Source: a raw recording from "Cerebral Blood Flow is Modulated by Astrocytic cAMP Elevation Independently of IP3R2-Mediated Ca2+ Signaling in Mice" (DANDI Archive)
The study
Astrocytes wrap the brain's blood vessels. The authors ask whether a rise in astrocyte cAMP changes vessel diameter in mouse cortex, and whether this needs calcium release through IP3R2. The collection includes light-driven cAMP production, IP3R2 knockouts, control mice, startle and whisker stimulation.

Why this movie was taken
It is one of several whisker-stimulation recordings made for comparison, and was not chosen for what it shows, so it may be uneventful. A male C57BL/6J mouse, about 20 weeks old, received 1 min of whisker stimulation; the start time is not stored. Somatosensory cortex is viewed from above with a one-photon macroscope (560 nm excitation). Astrocytes express Pink Flamindo, which brightens as cAMP rises; vessels are dark and single cells are not resolved. Left: fluorescence at fixed contrast. Right: smoothed change from the first 40 s, with each pixel's slow trend removed; mid-grey is no change, white brighter, black dimmer, spanning -2% to +2%. The 160 frames cover 0-636 s, about 4 s apart, each averaging 10 of every 20 raw frames (5 Hz). Motion is uncorrected; blood volume, movement and bleaching also alter brightness. Scale is not recorded; orientation may be rotated or mirrored.

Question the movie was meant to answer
Does astrocyte cAMP signal in somatosensory cortex change during a recording with whisker stimulation, and if so when, where and in which direction?

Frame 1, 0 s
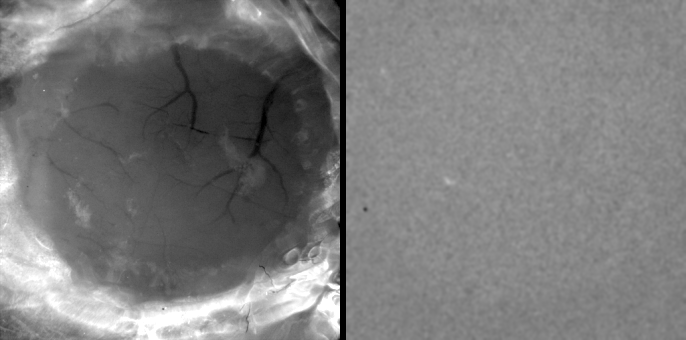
The astrocytes of this somatosensory cortex form a continuous sheet whose endfeet wrap the vessels, placing them between neurons and blood supply. In other work, noradrenaline and other transmitters acting on Gs-coupled receptors drive astrocytic adenylyl cyclase to make cAMP, which engages PKA and Epac and shifts metabolism over seconds to minutes. Whisker deflection excites barrel cortex through the thalamus, and it can also arouse the animal; local activity would favour a confined astrocyte response, arousal a widespread one. Neural activity also dilates arterioles within seconds, and the extra haemoglobin absorbs light, so a dimming need not mean falling cAMP. The recording asks whether Pink Flamindo, pooled over many astrocytes, rises or falls with the stimulus.

At present the cortex appears to be at rest. Branching surface vessels, the thickest probably veins, stand dark against diffuse reporter fluorescence from the tissue between them, inside a much brighter rim of bone or cement. The change map is almost uniformly mid-grey, with no regional or vessel-following pattern; this is partly built in, because the frame belongs to its own 40 s reference. The isolated bright and dark specks are too small and sharp to suggest a coordinated astrocyte response. Absolute cAMP cannot be read from this brightness.

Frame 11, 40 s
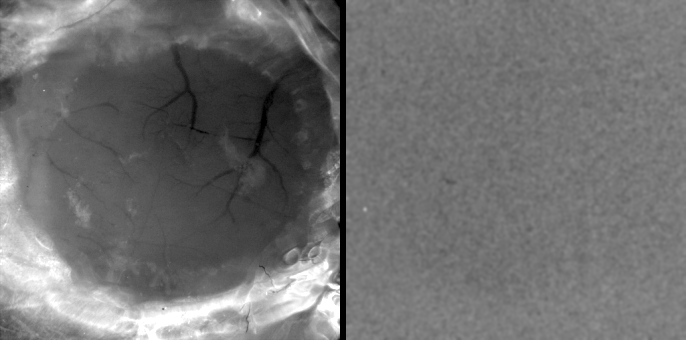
The astrocyte sheet stays near its resting cAMP level through these 40 s: Pink Flamindo shows no regional rise or fall, and no halo develops along the vessels. The change map slips from about 0.2% above to 0.2% below its reference over the cortex, and by roughly half as much over the bone or cement rim, which should have no responding astrocytes. Residual bleaching or lamp drift probably explains the shared part. The cortical excess, about 0.2%, is largely set by the first frame and could be slow blood filling or uneven bleaching as well as a small fall in cAMP.

One small feature does change. A short streak in the mid-left cortex, bright at 0 s, is dark from about 30 s onward, and the raw fluorescence there falls by somewhat less than 1% relative to its surroundings, as if a fine vessel segment were filling with absorbing blood. It is far too small for an astrocyte response. The surface vessels keep their branching and show no visible change in calibre, although small arteriole dilations would be missed at this resolution. Probably the whiskers have not yet been stimulated.

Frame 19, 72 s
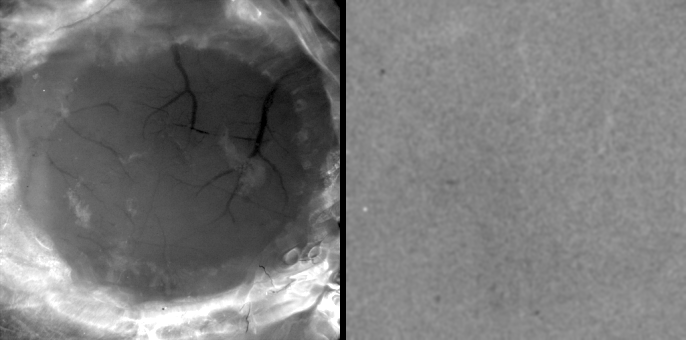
The cortex now gives its first localised response, but it looks like blood rather than astrocyte cAMP. From 68 s the lower central cortex dims by roughly a tenth of a percent relative to the tissue around it, within one 4 s step, and at 72 s two faint bright streaks lie along the two thickest surface vessels, probably veins. Together these fit functional hyperaemia: extra haemoglobin in active tissue absorbs light, while better-oxygenated blood reaches the veins and absorbs less, because oxyhaemoglobin absorbs less than deoxyhaemoglobin at 560 nm and in the red emission band. In other work, whisker stimulation of awake mice raises oxygenated and total haemoglobin in barrel cortex and washes out deoxyhaemoglobin [PMC4517464]. A cAMP rise would brighten the reporter, and astrocytic cAMP driven by noradrenaline takes about 30 s to peak [PMC6981284], so this step is too fast and of the wrong sign. A small cAMP fall cannot be strictly excluded.

Whisker stimulation therefore probably began at about 64-68 s. The other recordings of this series also change at 64-68 s, and in those with a clear dim patch it lasts roughly as long as the stimulation they received. Here the patch is weak, so the timing rests partly on them. The image does not shift measurably, which argues against movement.

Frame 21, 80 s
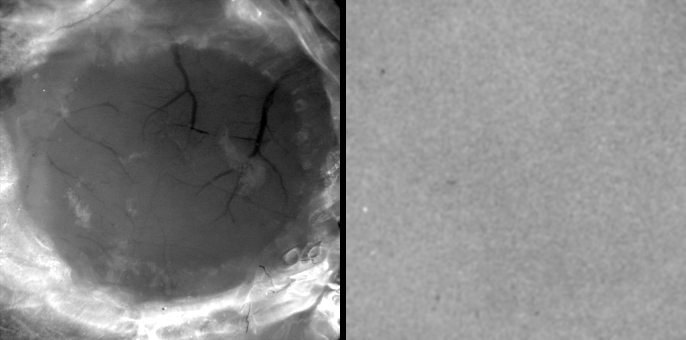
The cortex continues the blood-like response while the astrocyte sheet gives no separable cAMP signal. The two thick veins stay slightly brighter than their surroundings at 76-80 s, though less sharply than at 72 s, and the lower central cortex stays slightly dimmer. Persistence over three frames favours sustained hyperaemia, with more blood in the active tissue and better-oxygenated blood draining from it, over a momentary flicker.

The largest change is a whole-field one: the change map rises by about 0.4% between 72 and 80 s, most of it in one 4 s step. It comes about 10 s after the probable start of whisker stimulation, as an arousal-driven cAMP rise might. But it is just as large over the bone or cement rim, and almost the same percentage in the dimmest and brightest areas, which reporter-expressing astrocytes could not produce. A change in illumination or detection is likelier, although its timing suggests that it may be connected with the stimulation. Surface vessels keep their visible calibre.

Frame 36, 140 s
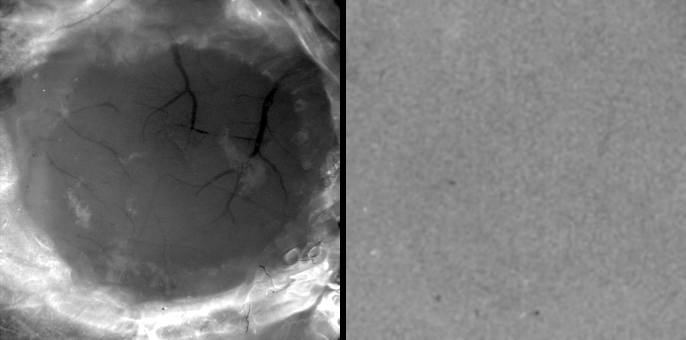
The cortex passes through what is probably the whole whisker stimulation and its end, without a cAMP response that stands apart from the rim. Pink Flamindo stays about 0.5% above reference from 76 to 120 s, then falls by about 0.3% at 124 s. The plateau lasts most of a minute, as a stimulus-driven response would, and ends about when a 1 min stimulation begun at 64-68 s should stop. The bone or cement rim nevertheless holds the same plateau and falls with it, so it cannot be read as astrocytic cAMP, and the cortex never rises above the rim by more than a tenth of a percent.

The vascular signs are more telling. The lower central dimming fades gradually and is gone by about 120 s, as though extra tissue blood were draining back. From 128 s the thick veins turn slightly darker than their surroundings, and at 140 s a dark streak follows the thickest one. Veins first brighter and then darker fit hyperaemia followed by a post-stimulus undershoot, with less oxygenated blood draining; an undershoot of cortical blood volume after whisker stimulation is known from other work [PMC12604857]. Vessel calibre shows no visible change.

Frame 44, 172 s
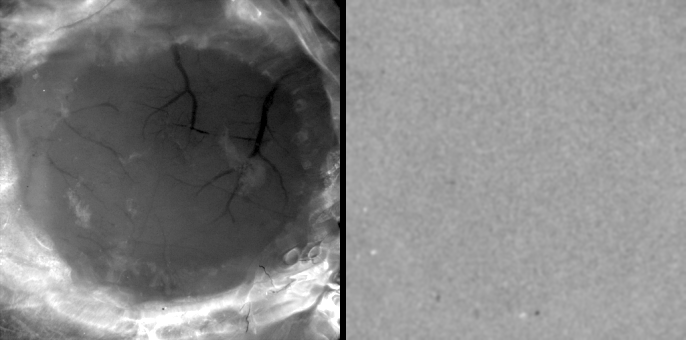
The astrocyte sheet again shows no localised cAMP response, now probably some 15-45 s after the whiskers were released. The reporter signal, still slightly above reference at 140 s, rises at 148 s, dips to about +0.1% at 152 s, then climbs to about +0.5% by 172 s. The bone or cement rim follows each turn, and no barrel-sized patch or perivascular halo emerges. A slow cAMP rise after the stimulus could span the cortex over such a time, since astrocytic cAMP can outlast its noradrenaline trigger [PMC6981284], but it should stop near the cortical edge, so lamp or detection drift remains likelier.

The slight darkening of the thick veins lingers to about 148 s, although the sharp streak of 140 s is already fainter at 144 s, and it is gone by 152-156 s. A venous undershoot recovering within about half a minute would behave this way; slight movement is less likely, because the image does not shift measurably. The mid-left dark streak persists unchanged, so it does not follow the venous response. Surface vessels keep their visible calibre.

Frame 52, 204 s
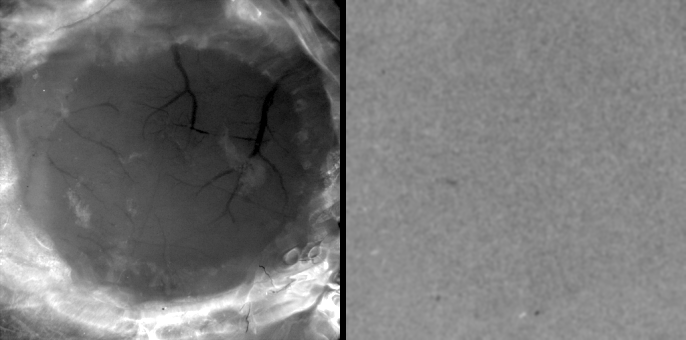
The astrocyte sheet still shows no localised cAMP response. The high reporter signal at 172 s falls back unevenly, by roughly four tenths of a percent, to near its reference level at 204 s. The cortex and the bone or cement rim share most of this, so lamp or detection drift again explains it better than astrocytes clearing cAMP. At 204 s the upper and central cortex is slightly dimmer than the lower left, but this is new and reaches the upper rim, so it is not yet a regional fall.

One small feature persists. The short dark streak in the mid-left cortex, present since about 30 s, stays in place with nearly constant contrast. It is far too small for a barrel-scale astrocyte response. Because it predates the probable stimulus and did not change with it, a fine vessel segment holding more absorbing blood for its own local reasons is likelier than a response to the whiskers. A faint dark line lies there in the raw fluorescence too, and the image does not move measurably. The large surface vessels keep their calibre.

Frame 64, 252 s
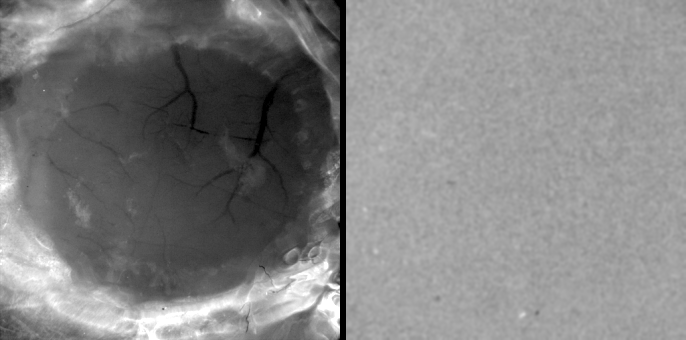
The astrocyte sheet still gives no cAMP response that can be separated from drift. Pink Flamindo flickers slightly above its reference level to 236 s, then the change map climbs by nearly half a percent by 252 s. The climb spans cortex and the bone or cement rim equally, as at 172 s, so lamp or detection drift remains likelier than an arousal-driven cAMP rise. The left side is slightly brighter at 252 s, but this reaches the rim and has no barrel-sized boundary; it would have to persist within the cortex to count. The upper and central dimming of 204 s comes and goes, then disappears by 244 s, so it was not a sustained fall.

The short dark streak in the mid-left cortex holds throughout. It looks weaker at 252 s, but by no more than its usual frame-to-frame flicker, so this is not evidence that a fine vessel is losing blood. The large surface vessels keep their calibre, with no renewed venous change.

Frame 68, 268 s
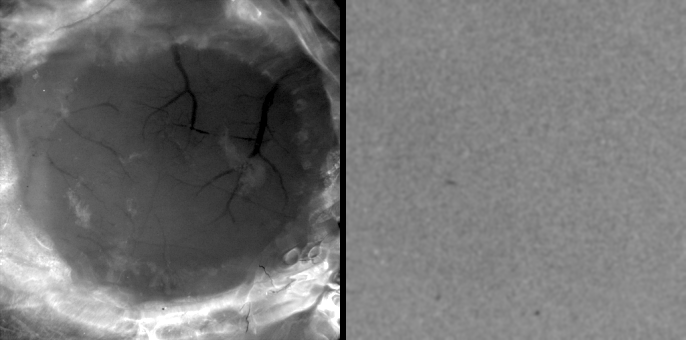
The astrocyte sheet still shows no cAMP response that stands apart from drift. The high reporter signal at 252 s holds roughly level to 264 s, then drops by about four tenths of a percent within a single 4 s step. Astrocytes would probably clear cAMP more gradually, over tens of seconds as phosphodiesterases degrade it. A blood-volume rise could dim cortex this quickly, but should largely spare the bone or cement rim, which falls just as far. A step in lamp output or detection fits best. A bright speck on the lower rim vanishes in the same step, but the rest of the image does not shift, so a moving particle there, rather than the head, is the simpler reading.

At 268 s the upper and left cortex may be slightly dimmer than the lower part, but this extends to the edges and rests on one frame. The left-sided brightening of 252 s did not persist. The short dark streak in mid-left cortex flickers but remains. The large vessels keep their calibre.

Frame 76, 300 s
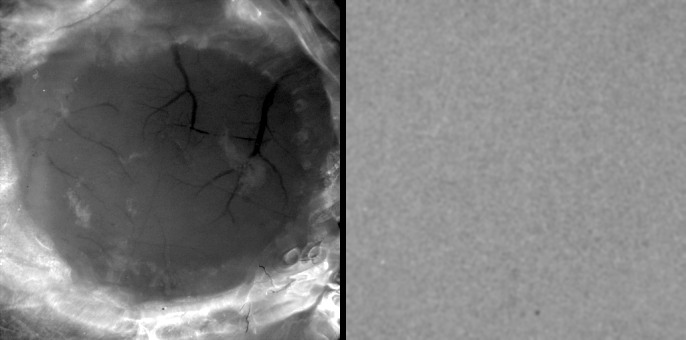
The astrocyte sheet still shows no cAMP response that stands apart from drift. Pink Flamindo rebounds at 272 s, falls to its lowest of the interval at 288 s, then climbs to its highest at 300 s, a swing of roughly half a percent. The cortex and bone or cement rim share each reversal, so fluctuating lamp output or detection explains them better than astrocytes repeatedly making and degrading cAMP. The left-central cortex may be slightly dimmer at 288 s, but this is gone by 300 s.

The short dark streak in mid-left cortex, steady for some four minutes, begins to fade from about 280 s and is almost lost at 300 s. The raw fluorescence there recovers over the same frames, so a fine vessel segment may be losing its extra blood; this is too small and too late to belong to the whisker response. A faint, thin bright line appears above it at 300 s, but rests on one frame. The large vessels keep their calibre.

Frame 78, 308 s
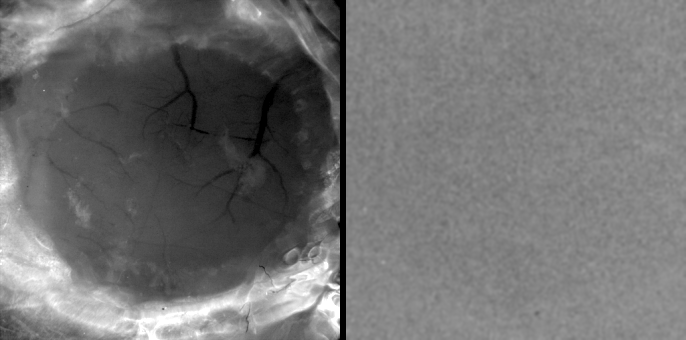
The astrocyte sheet still shows no cAMP response that stands apart from drift. Pink Flamindo falls from its 300 s high by roughly three tenths of a percent to near its reference level at 308 s, in two roughly equal 4 s steps. The cortex and the bone or cement rim fall together, so lamp or detection fluctuation remains likelier than astrocytes degrading cAMP. The upper and central cortex may be marginally dimmer than its surroundings at 304-308 s, but this has no clear edge and similar dimming has come and gone before.

The thin bright line seen at 300 s is gone by 304 s, so it does not support a lasting loss of blood from a nearby fine vessel. The short dark streak in mid-left cortex is no longer distinct from the mottling and the raw fluorescence there continues to recover, which fits a local store of absorbing blood emptying over tens of seconds. The large vessels keep their calibre.

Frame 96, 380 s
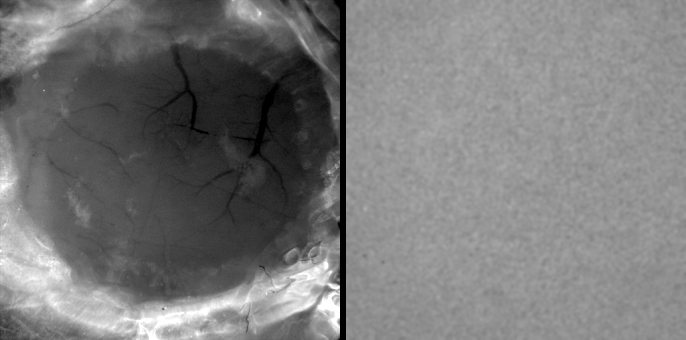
The astrocyte sheet shows no cAMP response that stands apart from drift in the minute to 368 s, and the rise at 380 s is not convincing. Pink Flamindo stays within about two tenths of a percent of its reference level, then jumps by about four tenths between 376 and 380 s. Arousal-driven cAMP synthesis would probably build over tens of seconds rather than in one 4 s step, and the bone or cement rim brightens too, so lamp or detection fluctuation probably accounts for most of it.

The cortex gains somewhat more than the rim, by a little over a tenth of a percent, most on the left and upper side, but this grades smoothly outward without a barrel-sized edge. A brief loss of absorbing blood from the tissue could add this much this fast; it would need to outlast the shared brightening to count. The large vessels keep their calibre, with no perivascular halo, and the short dark streak in mid-left cortex does not return, so whatever darkened it has stayed away for more than a minute.

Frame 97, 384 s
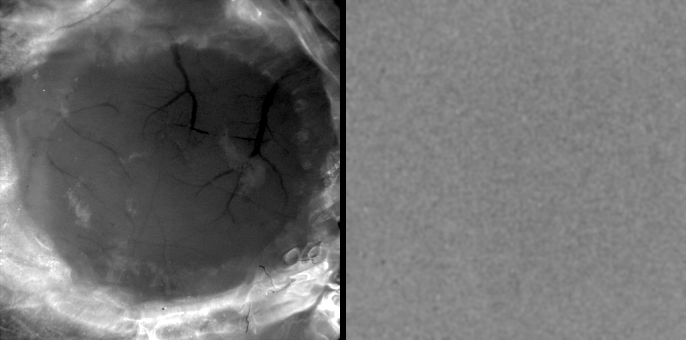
The astrocyte sheet does not hold the 380 s rise. Pink Flamindo falls back by three to four tenths of a percent within 4 s, ending close to its reference level. That argues against arousal-driven cAMP synthesis, because astrocytes would probably need tens of seconds for phosphodiesterases to clear a cortex-wide rise. The bone or cement rim falls too, but only about half as far. Fluctuating lamp output or detection therefore explains the shared half, while a rapid return of absorbing blood could have dimmed the cortex further.

The cortical excess is small, under two tenths of a percent, has no barrel-sized edge and simply undoes the excess gained at 380 s. The central and right cortex may end marginally dimmer than the left. The large vessels keep their calibre and no perivascular halo appears, so there is no sign of a larger vascular response.

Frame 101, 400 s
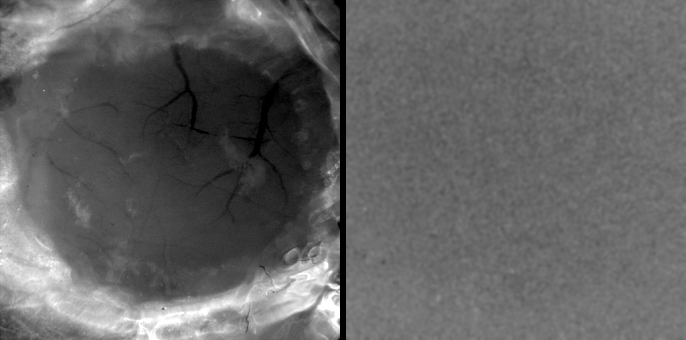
The astrocyte sheet shows its deepest dimming so far, but a fall in cAMP is still not the best reading. Pink Flamindo rises slightly at 388 s, drops by about three tenths of a percent by 392 s, holds, then drops again by about three tenths between 396 and 400 s, to nearly 0.4% below reference. Most of this reaches the bone or cement rim, and it comes in abrupt steps, so fluctuating lamp output or detection probably accounts for most of it.

The dimming is not quite even, however: the upper-left and central cortex ends about 0.15-0.2% darker than the rim, and a weaker central dimming is already present at 396 s. Extra blood in the tissue could absorb light this quickly, from spontaneous activity or arousal now that the whisker stimulation is probably long over, and a small cAMP fall cannot be excluded. The region has no barrel-sized edge, the large vessels keep their calibre, and similar dimming has faded before, so it must outlast the shared drop to count.

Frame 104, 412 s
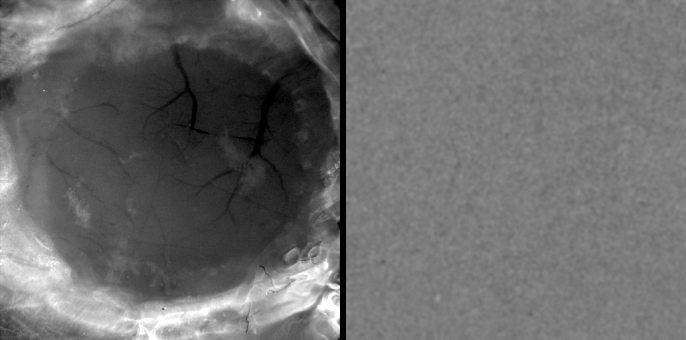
The astrocyte sheet loses the dimming of 400 s within 12 s, so this was not a sustained fall in cAMP. Pink Flamindo recovers by roughly three tenths of a percent and is close to its reference level at 412 s. The bone or cement rim brightens too, so fluctuating lamp output or detection probably explains most of the recovery, although it is more gradual than the abrupt drops before it.

At 404 s the central and left cortex lags slightly behind the right edge, then catches up by 408-412 s. A brief excess of absorbing blood draining from the tissue could produce this lag, and would fit the timing better than astrocytes resynthesising cAMP. The difference is barely above the mottling, however, and has no barrel-sized edge. The upper-left cortex is no longer darker than its surroundings, so it fails the persistence test set at 400 s. The large vessels keep their calibre and no perivascular halo appears.

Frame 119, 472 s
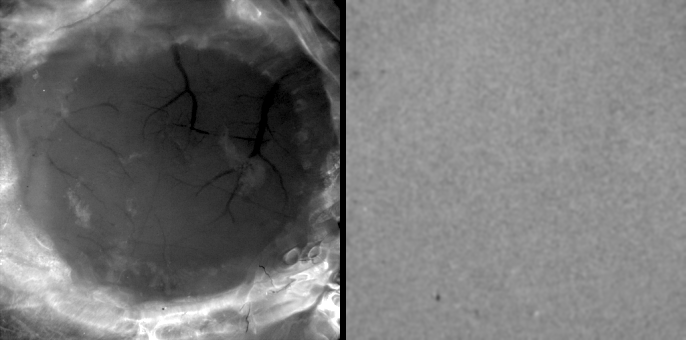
The astrocyte sheet brightens late in this minute, but a rise in cAMP is not the best reading. Pink Flamindo jumps by about 0.45% between 416 and 420 s, falls back by 428-432 s, reaches a low of about -0.25% at 460 s, then alternates from frame to frame before ending near +0.3% at 472 s. Such rapid reversals are too fast for astrocytes to have probably made and cleared cAMP, and the bone or cement rim follows them all.

The cortex swings somewhat more than the rim, ending about a tenth of a percent above it at 420-424 s, the largest cortical excess since the recording began, and slightly above it again at 472 s. Less absorbing blood or a small astrocyte contribution could add this, but it is brief and has no barrel-sized edge.

The lower-rim speck turns from bright to dark by 464 s and stays dark. The image as a whole does not shift then, so a moving particle is likelier than a movement of the head or window. The large vessels keep their calibre.

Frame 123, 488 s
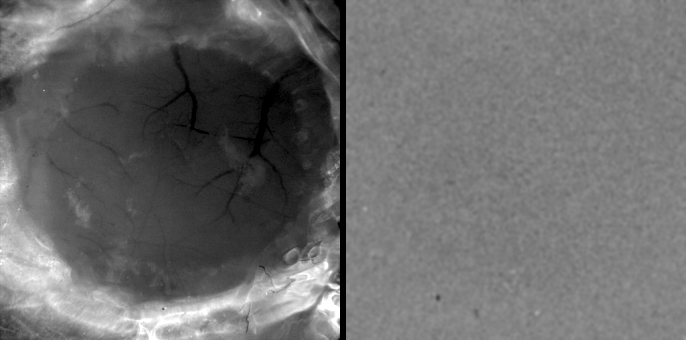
The astrocyte sheet does not keep the brightening of 472 s, which argues against a sustained, arousal-driven cAMP rise. Pink Flamindo holds its high level to 476 s, then declines over about 12 s by roughly 0.35%, ending near its reference level. This is more gradual than the one-step drops after 264 and 380 s, so speed alone cannot exclude cAMP clearance or slow blood filling. The bone or cement rim dims by more than half as much, so lamp or detection fluctuation probably explains most of it.

The left and central cortex ends marginally darker than the lower rim, again swinging slightly more than its surroundings. Extra absorbing blood could add this, but it has no barrel-sized edge and has faded before. The short mid-left streak looks faintly dark again in the change map, but the raw fluorescence there stays level with its recent value, so trend removal rather than a refilling vessel probably brings it back. The large vessels keep their calibre.

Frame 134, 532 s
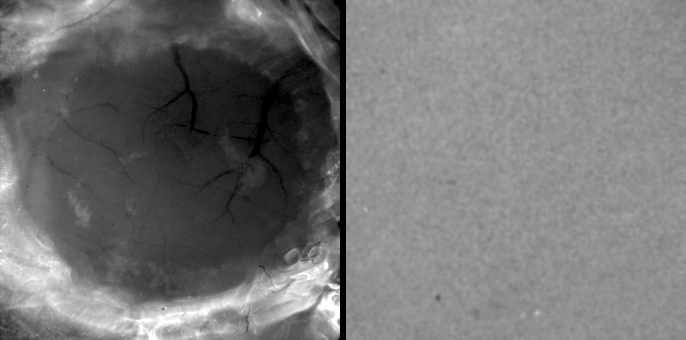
The astrocyte sheet still shows no cAMP response that stands apart from drift. Pink Flamindo wavers by two to three tenths of a percent, with a small high at 512 s and a larger one at 520 s, each lost within 4-8 s, too quickly for astrocytes to have probably made and cleared cAMP. It dips at 528 s, then climbs by about three tenths of a percent at 532 s. The bone or cement rim brightens with the cortex, so lamp or detection fluctuation remains likelier than an arousal-driven rise, and no barrel-sized patch emerges.

The marginal left and central dimming of 488 s is gone by 532 s, so it was not a sustained cAMP fall. The short mid-left streak in the change map flickers with the mottling and strengthens slowly on average, while the raw fluorescence there stays level with its surroundings, so a fine vessel filling or draining is not needed to explain it. The large vessels keep their calibre.

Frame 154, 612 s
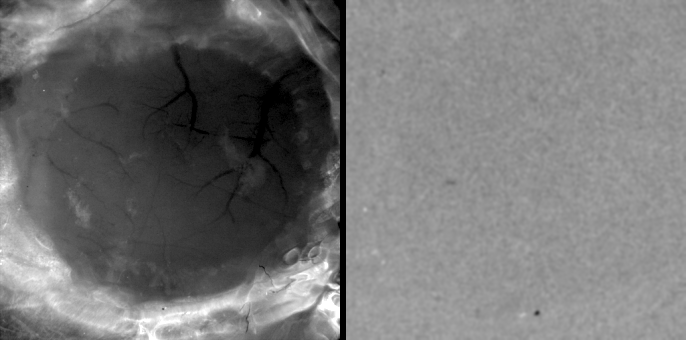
The astrocyte sheet nears the end of the recording with no cAMP response that stands apart from drift. Pink Flamindo dips to near reference at 552 s, rises to about +0.5% at 576-580 s, falls to +0.2% at 592-596 s, reaches +0.5% again at 600-604 s and eases back by 612 s. The bone or cement rim shares these swings and is slightly the brighter of the two at 576-580 s, so lamp or detection fluctuation remains likelier than changing cAMP synthesis. The left-central cortex is marginally brighter at 600 s and dimmer at 612 s; slight blood-volume changes could add this, but neither makes a barrel-sized patch.

The short mid-left streak is steadier in the change map, including at the bright frames, but the raw fluorescence there has barely changed, so trend removal probably shapes it more than blood does. A lower-rim speck flips from bright to dark between 544 and 548 s without any shift of the image, so a moving particle is likelier than head movement. The large vessels keep their calibre.

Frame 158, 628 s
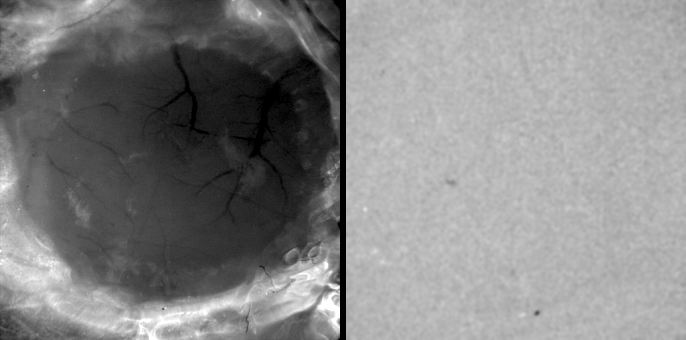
The astrocyte sheet meets the largest brightness swing of the recording so far, but it is still not a convincing cAMP response. Pink Flamindo rises at 616 s, falls by nearly half a percent at 620 s, partly recovers, then jumps by about half a percent between 624 and 628 s, to nearly +0.9%, the highest level yet. The bone or cement rim follows each reversal and reaches almost the same level, so fluctuating lamp output or detection remains likelier than an arousal-driven rise. The upper and central cortex is marginally darker than the lower rim at 620 s, but levels out by 628 s; brief extra tissue blood could contribute.

A faint dark streak follows the upper part of one thick surface vein at 624 s and, more weakly, at 628 s. Unlike the venous changes around the probable stimulation, it appears in a single vein and a couple of frames, so a brief spontaneous fall in oxygenation is only a guess. The short mid-left streak in the change map persists through both dim and bright frames, so it is independent of the shared swings. Vessel calibre shows no visible change.

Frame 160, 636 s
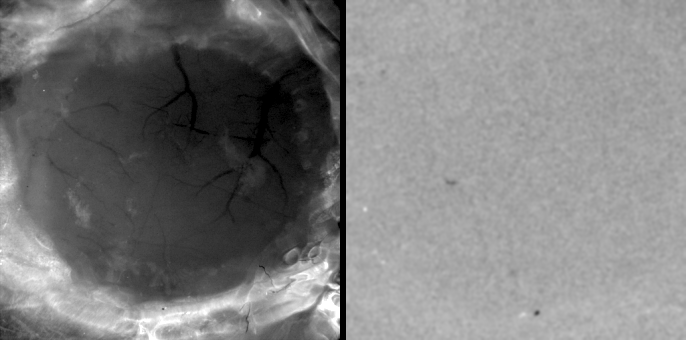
The astrocyte sheet ends the recording without a cAMP response that stands apart from drift. Pink Flamindo loses about half of the 628 s jump within 4 s, then holds near +0.6% to 636 s. The bone or cement rim stays equally high, so lamp or detection fluctuation, or imperfect trend removal at the end of the record, remains likelier than raised cAMP. The left and central cortex ends about a tenth of a percent below the rim; extra tissue blood could add this, but it has no barrel-sized edge.

The vein streak is lost by 632 s, so it was brief. The short mid-left streak stays dark in the change map but not in the raw fluorescence, where it had recovered by about 320 s. Vessel calibre shows no visible change.

Across the recording, the one response with a likely tie to the whiskers is vascular: lower central dimming and brighter veins from 68-72 s, followed by slightly darker veins at 128-148 s. Cortical fluorescence stays within about 0.15% of the rim's change throughout. A small, slow or cell-scale cAMP response remains possible, because detrending, shared fluctuations and blood absorption could hide it.

